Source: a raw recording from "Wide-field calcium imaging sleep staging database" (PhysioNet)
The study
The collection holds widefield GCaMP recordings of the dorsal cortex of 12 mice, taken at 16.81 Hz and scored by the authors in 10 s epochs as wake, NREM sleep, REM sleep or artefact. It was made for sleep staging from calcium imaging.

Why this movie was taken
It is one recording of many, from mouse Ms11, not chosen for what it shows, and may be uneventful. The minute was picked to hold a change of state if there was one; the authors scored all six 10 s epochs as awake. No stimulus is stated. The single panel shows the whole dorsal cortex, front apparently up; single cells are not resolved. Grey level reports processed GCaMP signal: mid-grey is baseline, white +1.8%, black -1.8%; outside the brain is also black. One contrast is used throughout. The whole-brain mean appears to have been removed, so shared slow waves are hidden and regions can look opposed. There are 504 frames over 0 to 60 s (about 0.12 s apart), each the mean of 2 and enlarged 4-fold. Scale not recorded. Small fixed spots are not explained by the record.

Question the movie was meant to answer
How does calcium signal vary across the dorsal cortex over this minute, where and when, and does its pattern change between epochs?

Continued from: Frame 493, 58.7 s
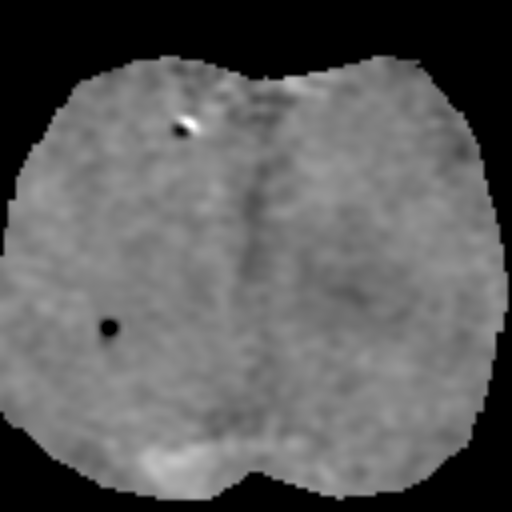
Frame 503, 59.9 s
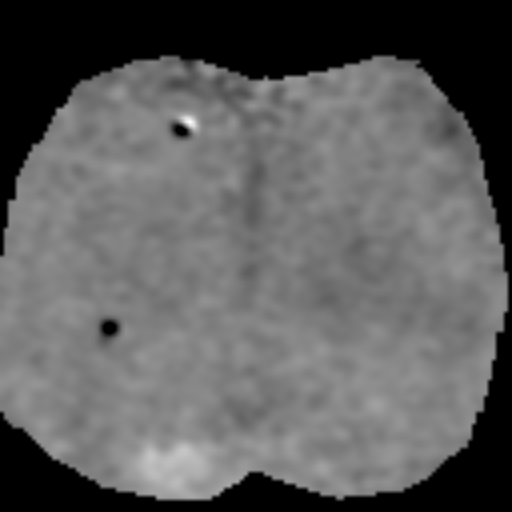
The cortex ended the minute quietly, with no new bout of neuronal firing evident. Neurons at both front-lateral margins stayed near baseline, apart from a small low patch opposite the dark spot, where the last bout had been. That could be an after-dip in activity or residual blood change.

The midline stayed mildly low, about 0.3% below baseline, with only small flicker and a slight recovery by 59.9 s, so a lasting level of sinus blood or weaker medial firing explains it better than pulsing. No regular breathing-like rhythm stands out. The fixed front spot kept its form and the rear margin did not jolt, so any displacement was small.

The rear rise on the dark-spot side persisted as a compact patch, much weaker across the midline. Lasting since the movement, about nine seconds, without a matching partner, it suits slow blood change or a lasting shift better than visual firing. The soft mid-lateral dip opposite the dark spot also persisted, so it is not mere flicker, though its cause is unclear.

Across the minute, slow one-sided margin bouts, brief paired foci and probable movements recurred on a mostly even cortex, consistent with continuous wakefulness.

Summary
Neurons across the dorsal cortex admit calcium when they fire. GCaMP pools this over many cells and neuropil, while callosal, thalamic and neuromodulatory inputs can coordinate regions. This cortex stayed mostly near baseline, interrupted by local events of three kinds. Front-lateral neurons opposite the dark spot probably fired in slow bouts lasting two to three seconds, peaking near 2.5, 15, 29.3, 41.8 and 56.3 s; the other margin had weaker slow rises at other times. Brief, compact foci appeared at both margins together (clearest at 8.3, 18.7, 32.7, 39.4, 44.3 and 51.3 s), often within 0.4 s of a jolt at the rear margin. Mid-lateral neurons, roughly somatosensory or parietal, probably contributed softer rises from 12.7 and from 23.4 to 27.2 s, strongest on one side.

The mouse probably also moved, shifting the brain and venous blood, most clearly at 11.0 to 12.4, 22.0 to 23.8, 29.2 to 29.8, 33.7 to 36.0 and 49.6 to 51.1 s. The rear margin then reversed sign within tenths of a second, and the midline surged and at times collapsed faster than even fast GCaMP decays. These signals are probably mainly vascular or mechanical. The minute ended quietly.

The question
Partly. Signal varied most at the front-lateral margins, midline and rear margin, and least across the broad cortex between them. Epochs differed in their mixture: a slow bout dominated the first; movements were strongest in the second to fourth and early in the sixth; the fifth held margin bouts with only brief jolts until 49.6 s. No lasting new pattern appeared, consistent with the authors' continuous wake score. In two other recordings of this mouse, margins and rear tended to vary less in NREM epochs, though one quiet awake epoch looked much the same. The frames at 0.0 and 59.9 s show the even baseline, 44.4 s paired foci, 15.4 and 56.4 s slow one-sided bouts, and 22.9 and 50.3 s probable displacement. Mean removal hides shared slow waves, so the movie cannot exclude sleep-like dynamics or firmly separate neurons from blood and motion.

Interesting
1. Paired front-lateral foci follow rear jolts: they rise about 0.6% on average within half a second, more than chance, whereas the slow one-sided bouts are not locked to them. A brief movement with bilateral orofacial firing could explain this; chewing and licking shift the brain in other work (PMC12119086). Confidence is high for the timing, low to moderate for firing rather than edge motion. In other recordings of this mouse the locking was clear in one and not in another. Face video and calcium-independent reflectance would test it.

2. Mid-lateral cortex rose softly around the movements at 12.8 and 23.4 to 27.2 s, well above its surroundings and with a faint opposite partner. This could be sensory feedback or shared thalamic drive. Confidence is moderate. Aligning many events to tracked movement, then blocking sensory input, would test it.

3. The midline repeatedly gained the same side branch (11.1, 22.6, 29.3, 33.9 and 50.6 s), which later appeared faintly dark at 36.3 s. This suggests a vein joining the sagittal sinus. Confidence is fairly high for a vessel, lower for blood change over displacement. A slower midline plateau of about 0.5% from 16.3 to 22 s could be blood or medial firing. A vessel map, motion tracking and multiwavelength reflectance would separate these.

